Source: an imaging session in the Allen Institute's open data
# Somatostatin cells that wait: for a second flash, the right gaze or a film

For an hour, most of the somatostatin neurons in this patch of mouse visual cortex looked nearly idle. The mouse was watching flashed photographs to earn water, and just three of the twenty cells gave large, regular responses. Then the task ended, a film began, and eighteen of the twenty came on strongly. The typical cell answered its best moment of film more than six times as strongly as its best photograph.

The quiet hour shows what else these inhibitory cells wait for. They answered the second flash of a picture twice as strongly as the first. They answered more than twice as strongly when the pupil was wide. And a single eye movement could turn a cell's response to an unchanged picture fully on or off.

## The cells and the experiment

Somatostatin (Sst) neurons inhibit the dendrites of pyramidal cells, the main excitatory cells of cortex. Other work has established three things that matter here. They collect excitation from a wide region and respond well to large, high-contrast stimuli (Dipoppa et al., 2018; Millman et al., 2020). Their excitatory synapses facilitate, growing stronger during a train of spikes, so that the inhibition they supply comes late. And they inhibit, and are inhibited by, another class of interneuron, the VIP cells.

This session, from the Allen Institute's Visual Behavior project, followed 20 Sst-labelled cells 275 µm deep in the primary visual cortex of one six-month-old male. A calcium indicator reported their activity 31 times a second. Activity is given as percentage brightening over a cell's resting fluorescence, with the glow of surrounding fibres removed. Flash responses also discount what remained from the previous flash.

One of eight photographs was flashed for a quarter of a second every 0.75 seconds, and the mouse was rewarded for licking when the photograph changed. About 3% of flashes were left out. The mouse had trained on other pictures and had met this set in three earlier sessions. Five minutes of grey screen came before and after the task, followed by ten showings of a 30-second film.

The mouse caught 99 of 115 changes, but it was impatient. It began a bout of licking about every four seconds, and licked on 5 of 16 sham changes. Because early licks postponed the next change, one picture could repeat for more than a minute. It almost never ran.

## 1. A film recruits cells that photographs barely reach

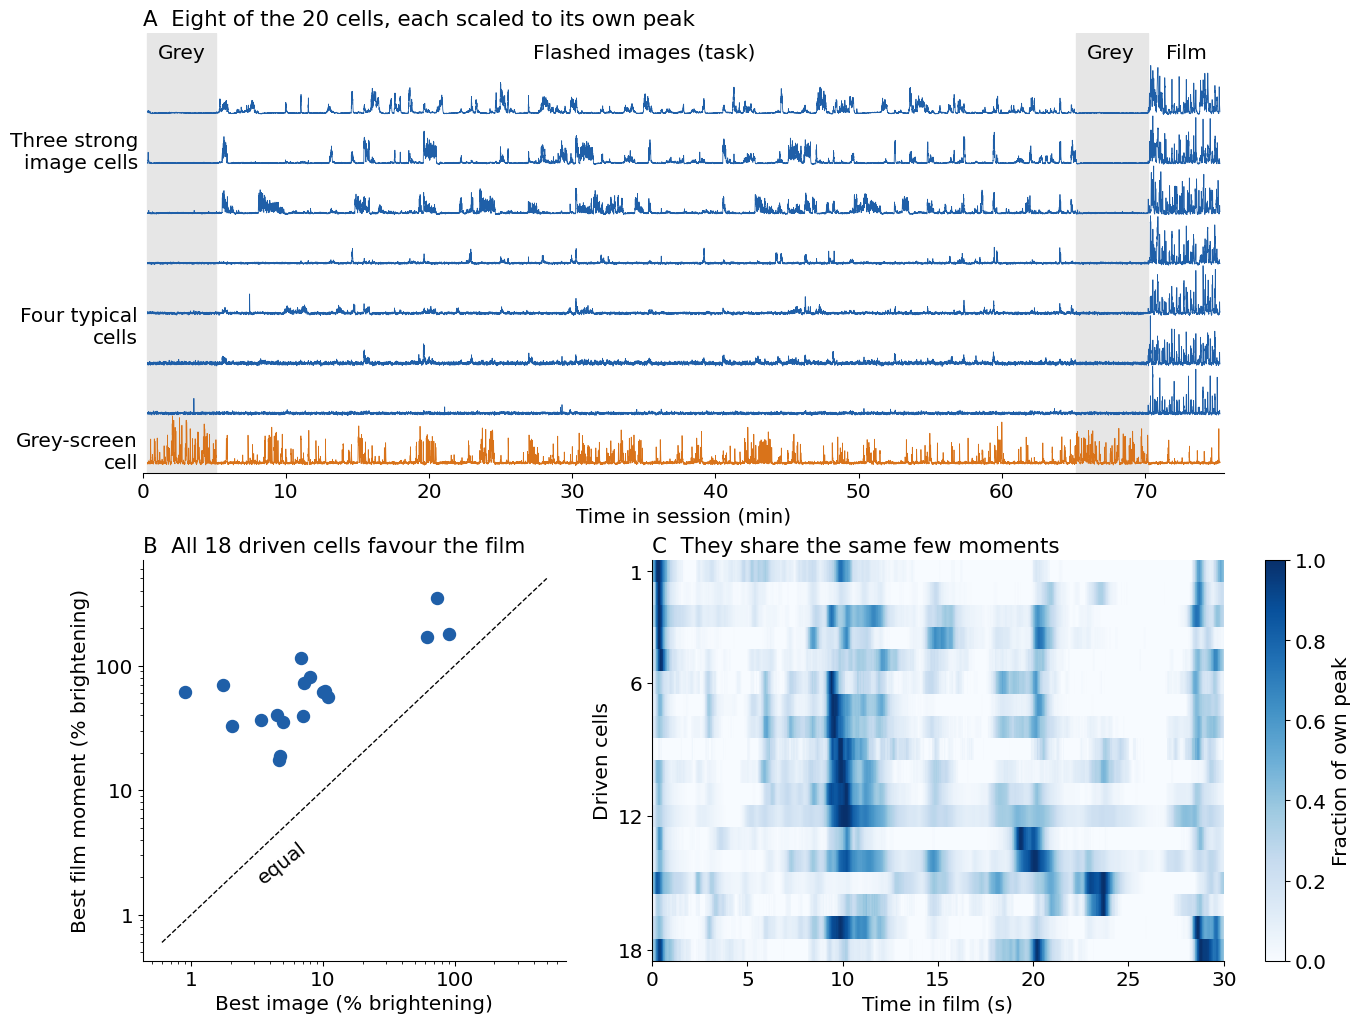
Eighteen cells were excited while something was on the screen, and I call them the driven cells. The other two are described at the end.

On the grey screen the driven cells were almost silent. Together they produced eight calcium transients (brightenings of at least 20%) in nearly ten minutes. The median cell produced 0.9 a minute during the task and 9 a minute during the film. Its best photograph brightened it by 7%. Its best moment of film, chosen and measured on different showings, brightened it by about 60%. All 18 favoured the film, by a median factor of 6.6.

Much of this gap arises because a film offers more candidate moments and lets calcium accumulate for longer. Limited to eight random moments, the film won fourfold. Limited to the rise within 0.3 seconds, and set against the strongest flashes of the best photograph, it won threefold, with 16 cells favouring it. Under both handicaps its lead shrank to 1.4-fold. The film did not win by arousing the mouse, whose pupil was on average no wider than late in the task. Nor had the cells simply become more responsive, since their flash responses did not grow over the hour.

The film drove the cells reliably and together. Single showings correlated at a median of 0.57, above chance in every cell. Twelve cells peaked at one of just two moments, five at the cut where the film restarted and seven about ten seconds in. Neighbours had more similar time courses than distant cells.

Spontaneous activity held no detectable trace of this teamwork. Pairs of cells correlated at 0.43 during the film, 0.19 during the task and 0.03 on grey. The pairs most alike in the film were not especially alike on grey, although there was very little activity to compare. The cells also showed no rebound when the task or the film ended.

One candidate mechanism is the facilitating input. Continuous motion should keep nearby pyramidal cells firing long enough for their synapses onto Sst cells to strengthen, whereas a brief flash may end too soon. The film also differed in content, familiarity and the absence of a task, so this session cannot single out motion as the cause.

## 2. Most photographs reach a few cells, and one reaches nearly all

The weak responses to photographs were nonetheless real and selective. Seventeen of the 18 driven cells responded significantly to at least one, starting about 100 ms after it appeared. For the median cell, only two of the eight photographs reached half of its best response. These preferences held across separate runs of the same pictures, with a median correlation of 0.94.

One photograph dominated. It was the favourite of nine cells and drove 16 to at least half their best response, which each other picture did for only one to six cells.

The cells were unequal too. Three, each preferring a different picture, brightened by 61–91% to their best photograph and supplied 71% of the summed response. None of the other fifteen exceeded 11%. These three were also among the four brightest at rest, and background light shrinks the percentages of dim cells. With each cell scaled to its own film peak, their share was only 31%.

Sst inhibition is often pictured as a blanket that follows average local activity. In this patch, its source changed with the picture. A high threshold would explain both this and the film result: most flashes push only the best-matched cells into vigorous firing, while a strong stretch of film pushes nearly all of them. The indicator understates sparse spiking, so the contrast in spikes is probably smaller than the contrast in light.

## 3. The second flash counts double

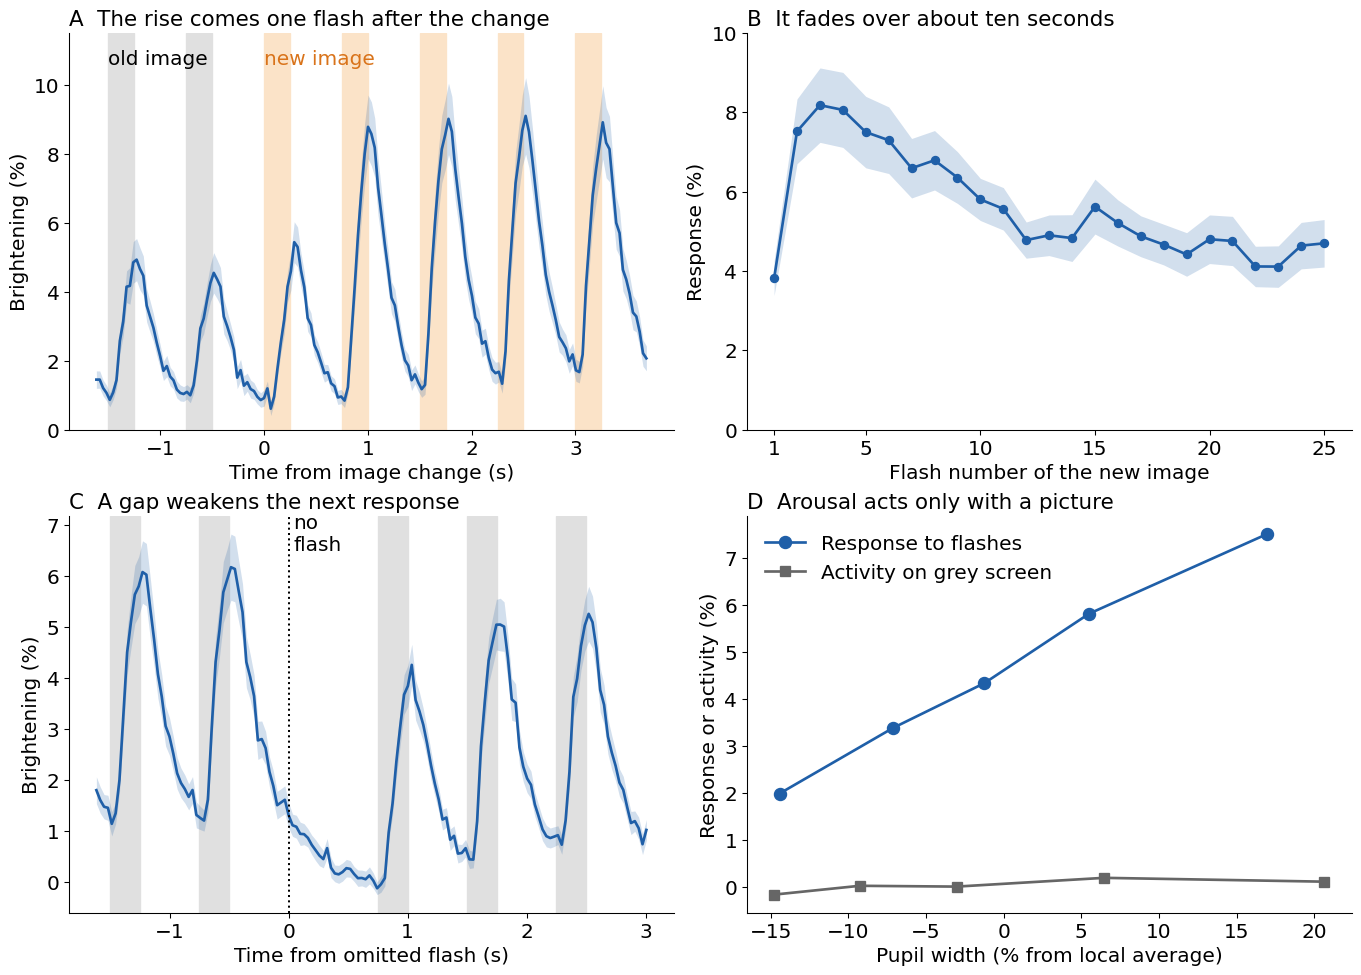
The change of picture is the event that matters to the mouse, yet on average the cells barely marked it. Their response to the first flash of a new picture was 1.1 times their response to the last flash of the old one, a difference within chance, although four cells did respond more.

The large response came one flash later. It rose from 3.8% to 7.5%, a factor of 2.0 (95% interval 1.8–2.2). The increase appeared on 90 of 114 changes and for seven of the eight pictures. Seventeen cells showed it, eleven of them significantly. The first response was also unusually slow, reaching half its height at 194 ms, against about 135 ms for the flashes before and after it. Responses stayed high through the fourth flash, then lost most of the gain over about ten seconds.

The mouse typically licked 0.43 seconds after the change, so this extra activity arrived after the decision had been made. That raises the possibility that licking or reward caused it. Three observations argue that they are not the main cause:

- Unrewarded licks at an unchanged picture widened the pupil almost as much, but raised the next response only 1.2-fold.
- On the third of changes with the least dilation, essentially none, the response still grew 1.8-fold.
- On 14 missed, unrewarded changes it grew 1.9-fold. This is weaker evidence, because the sample is small and the mouse often licked late.

The persistence of the increase did depend on the outcome. From the third to the seventh flash, responses were about 1.4 times the picture's average after a reward and 0.75 times after a miss. Repetition probably starts the increase, and the arousal of drinking probably prolongs it.

The surrounding glow behaved differently. It nearly doubled on the change flash itself, and if it is left in, the cells show a 1.3-fold change response. Sst dendrites, axons or out-of-focus cells may therefore register the change before these cells respond in strength. The second-flash increase survives either way, at 1.65-fold with the glow included.

Over days, Sst cells in layer 4 are known to become more active as a stimulus grows familiar (Hayden et al., 2021). The cells here showed a bias in the same direction within one second. My guess is that this gives a new picture one lightly inhibited pass through the pyramidal dendrites. The bias was not a simple tally of familiarity, however, since long repetition wore it away.

## 4. A gap weakens the next response

When a flash was left out, the driven cells gave no response at the expected time. More surprisingly, the rest did them no good. The flash after the gap evoked only 69% of the response before it (95% interval 61–79%, over 138 omissions). Across the same interval without a gap the figure was 97%. Depending on how activity was estimated, the loss ranged from a fifth to a half. The pupil was unchanged, and the following flash had recovered to 87%.

Simple fatigue predicts the opposite. This result and the second-flash increase both suggest that one response primes the next, and that the priming fades noticeably when the blank lengthens from 0.5 to 1.25 seconds. Some of it carried across pictures: cells answered a new picture more strongly if the old one had also driven them.

The indicator may contribute, because it can brighten disproportionately when calcium is left over. That could mimic much of both effects in the three strong cells. But the other fifteen had on average returned to rest before the second flash, and still showed both effects.

Facilitation of the excitatory synapses could produce this pattern. So could inhibition from VIP cells, which in this task are driven by novel pictures and, with familiar ones, ramp up during omissions (Garrett et al., 2020). Neither the synapses nor the VIP cells were recorded here.

## 5. Arousal multiplies responses but does not create them

The driven cells responded 2.4 times as strongly in the widest third of pupil sizes as in the narrowest, for the same picture at a similar point in its run. The pupil differed by only 29% in width between those conditions. All 18 cells responded more, 14 of them significantly. The factor was still 2.2 when the wheel was motionless.

True running cannot be assessed, because the mouse exceeded 5 cm/s for only 0.3% of the session. Brief shuffles on the wheel came with 1.7-fold larger responses, significantly so in 15 cells, and again no driven cell was suppressed.

On the grey screen, equally large swings of the pupil did almost nothing. Mean activity stayed within about 0.2% of rest at every pupil size, and shuffling did not raise it.

An influential model holds that an active state silences Sst cells by way of VIP cells. Later studies found that running instead boosts Sst cells when there is something to see (Pakan et al., 2016; Dipoppa et al., 2018). These cells follow the later account, and do so in a mouse that is sitting still. They probably inherit stronger drive from aroused pyramidal cells, perhaps with direct help from acetylcholine. Pupil size, licking, movement and time since the last change all varied together, so the factor describes that whole state. The pupil's own share was under 1% of the median cell's flash-to-flash variance. A wider pupil also admits more light.

## 6. A glance can switch a cell on or off

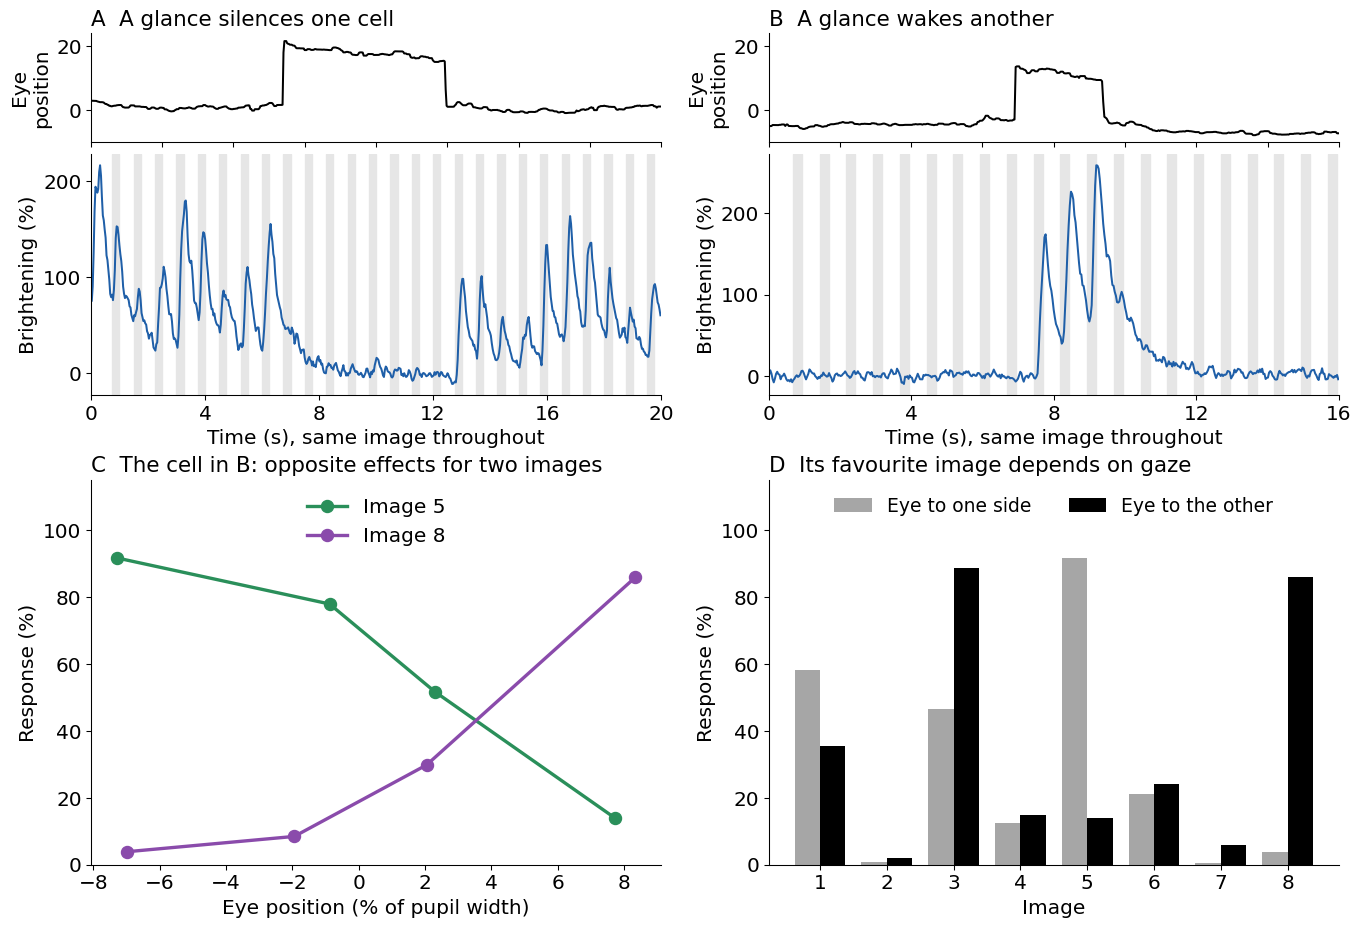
The mouse made 144 detectable sideways eye movements during the task, typically shifting the pupil by about a seventh of its width. Some had drastic effects, as in two examples chosen for clarity. In the first, a cell's response to a repeating picture fell from 88% to 4% when the eye moved. It came back when the eye returned six seconds later. In the second, a silent cell brightened by more than 150% on each of three flashes while the eye was displaced, then fell silent again.

For that second cell, gaze changed which pictures it preferred. With the eye toward one side, it responded at 92% to one photograph and 4% to another. With the eye toward the other side, those responses were 14% and 86%. The same opposition appeared immediately across individual eye movements, with correlations between eye shift and response change of −0.77 for the first picture and +0.73 for the second. Arousal or a shift of focus should push the responses to both pictures the same way, so neither explains the reversal.

The effect was common but usually smaller. In about half of the 18 cells, eye position reliably improved the prediction of responses in held-out runs, beyond picture, pupil, movement, repetition and drift. It accounted for an additional 3%, 7% and 17% of the flash-to-flash variance in the three strong cells, and 2% in the median cell.

The simplest explanation is that moving the eye slides a different part of the photograph over the cell's receptive field. No special eye-position signal is needed. If so, these cells, known for pooling over space, can be sharply sensitive to where features fall, and some of what looks like random variation in inhibition is a faithful response to a shifted retinal image.

## 7. Two cells work when the picture is absent

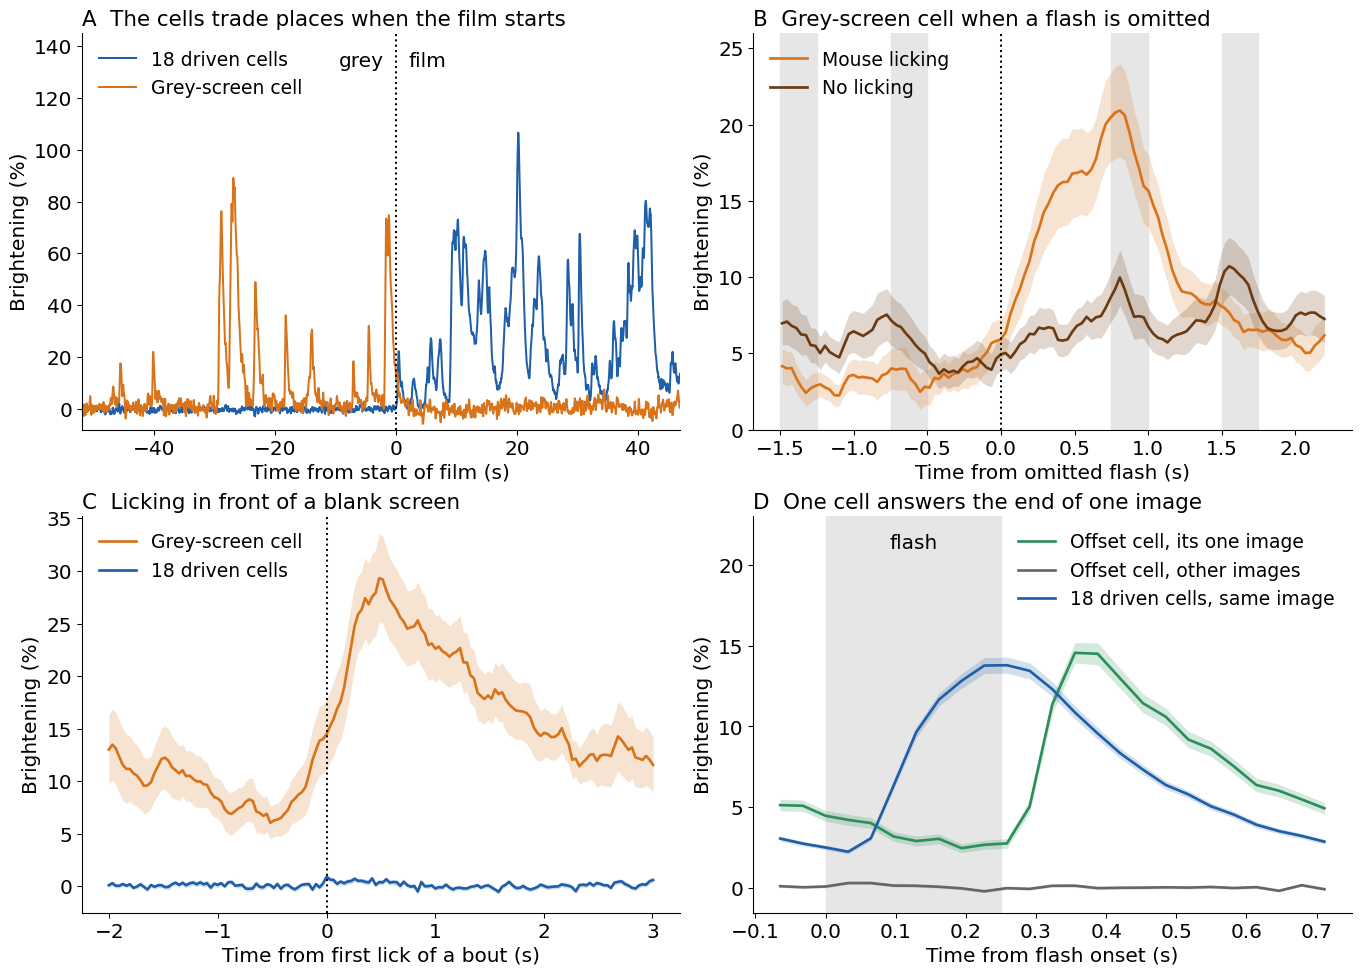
One cell reversed the majority pattern. It produced 11 transients a minute on the grey screen, 6 during the task and 2 during the film. The photographs quieted it unequally: two held it to about one transient a minute, while another left it as active as on grey. Within the film it was active only between about 21 and 28 seconds, mostly when the driven cells were at their quietest.

This grey-screen cell burst on 26% of omissions, against 7% of ordinary flashes, which at first suggests a signal of violated expectation. But it was also tied to licking. In front of the blank screen before the task, its activity rose from 7% to 25% at the start of lick bouts, while the driven cells hardly stirred. When the mouse was not licking, the cell burst on 3% of flashes, 14% of omissions and 11–16% of equal stretches of plain grey. An omission thus restored its ordinary blank-screen activity. With licking, it burst on 39% of omissions and 24% of grey stretches, so a small extra effect of the omission remains possible.

The economical reading is that the cell receives a drive related to movement or arousal, which most pictures suppress. Its Sst neighbours could supply that suppression, but its activity during the task was uncorrelated with theirs, which gives the idea no support.

The other exception responded when one particular photograph disappeared. It stayed quiet during the flash, began to rise about 50 ms after the picture ended, and peaked about 110 ms after it ended. The rise averaged 10% and appeared in all 16 runs of that picture. No other photograph produced more than about 1%. This cell too was active on grey, at two transients a minute, and nearly silent in the film.

Its one picture was the favourite of half the driven cells, so rebound from strong inhibition is a plausible cause. Input from cells that respond to that picture's disappearance would serve equally well. Either exception could be a distinct Sst subtype, or not an Sst cell at all, since this mouse line also labels a few fast-spiking interneurons (Hu et al., 2013).

## How far this reaches

These are twenty cells in one plane of one mouse, and the population averages lean on the three strongest. A few of the smallest may be dendrites rather than cell bodies. Cells are found by their activity, so ones that never fired would be missed and ones that favour the film may be over-represented. The field slid sideways by about two cell widths during the session. The images were realigned, and the second-flash increase was the same in both halves of the task, but small changes of focus cannot be excluded. The pictures and film were not available for inspection, so the features that drove the cells are unknown.

Within those limits, the session suggests inhibition that is held in reserve. Most of these Sst cells did almost nothing without visual input and little for flashed pictures. They did more for a picture's first few repeats, at the right gaze and in an alert animal, and most of all for a film. The hour of flashed pictures alone would have badly understated what they can do.

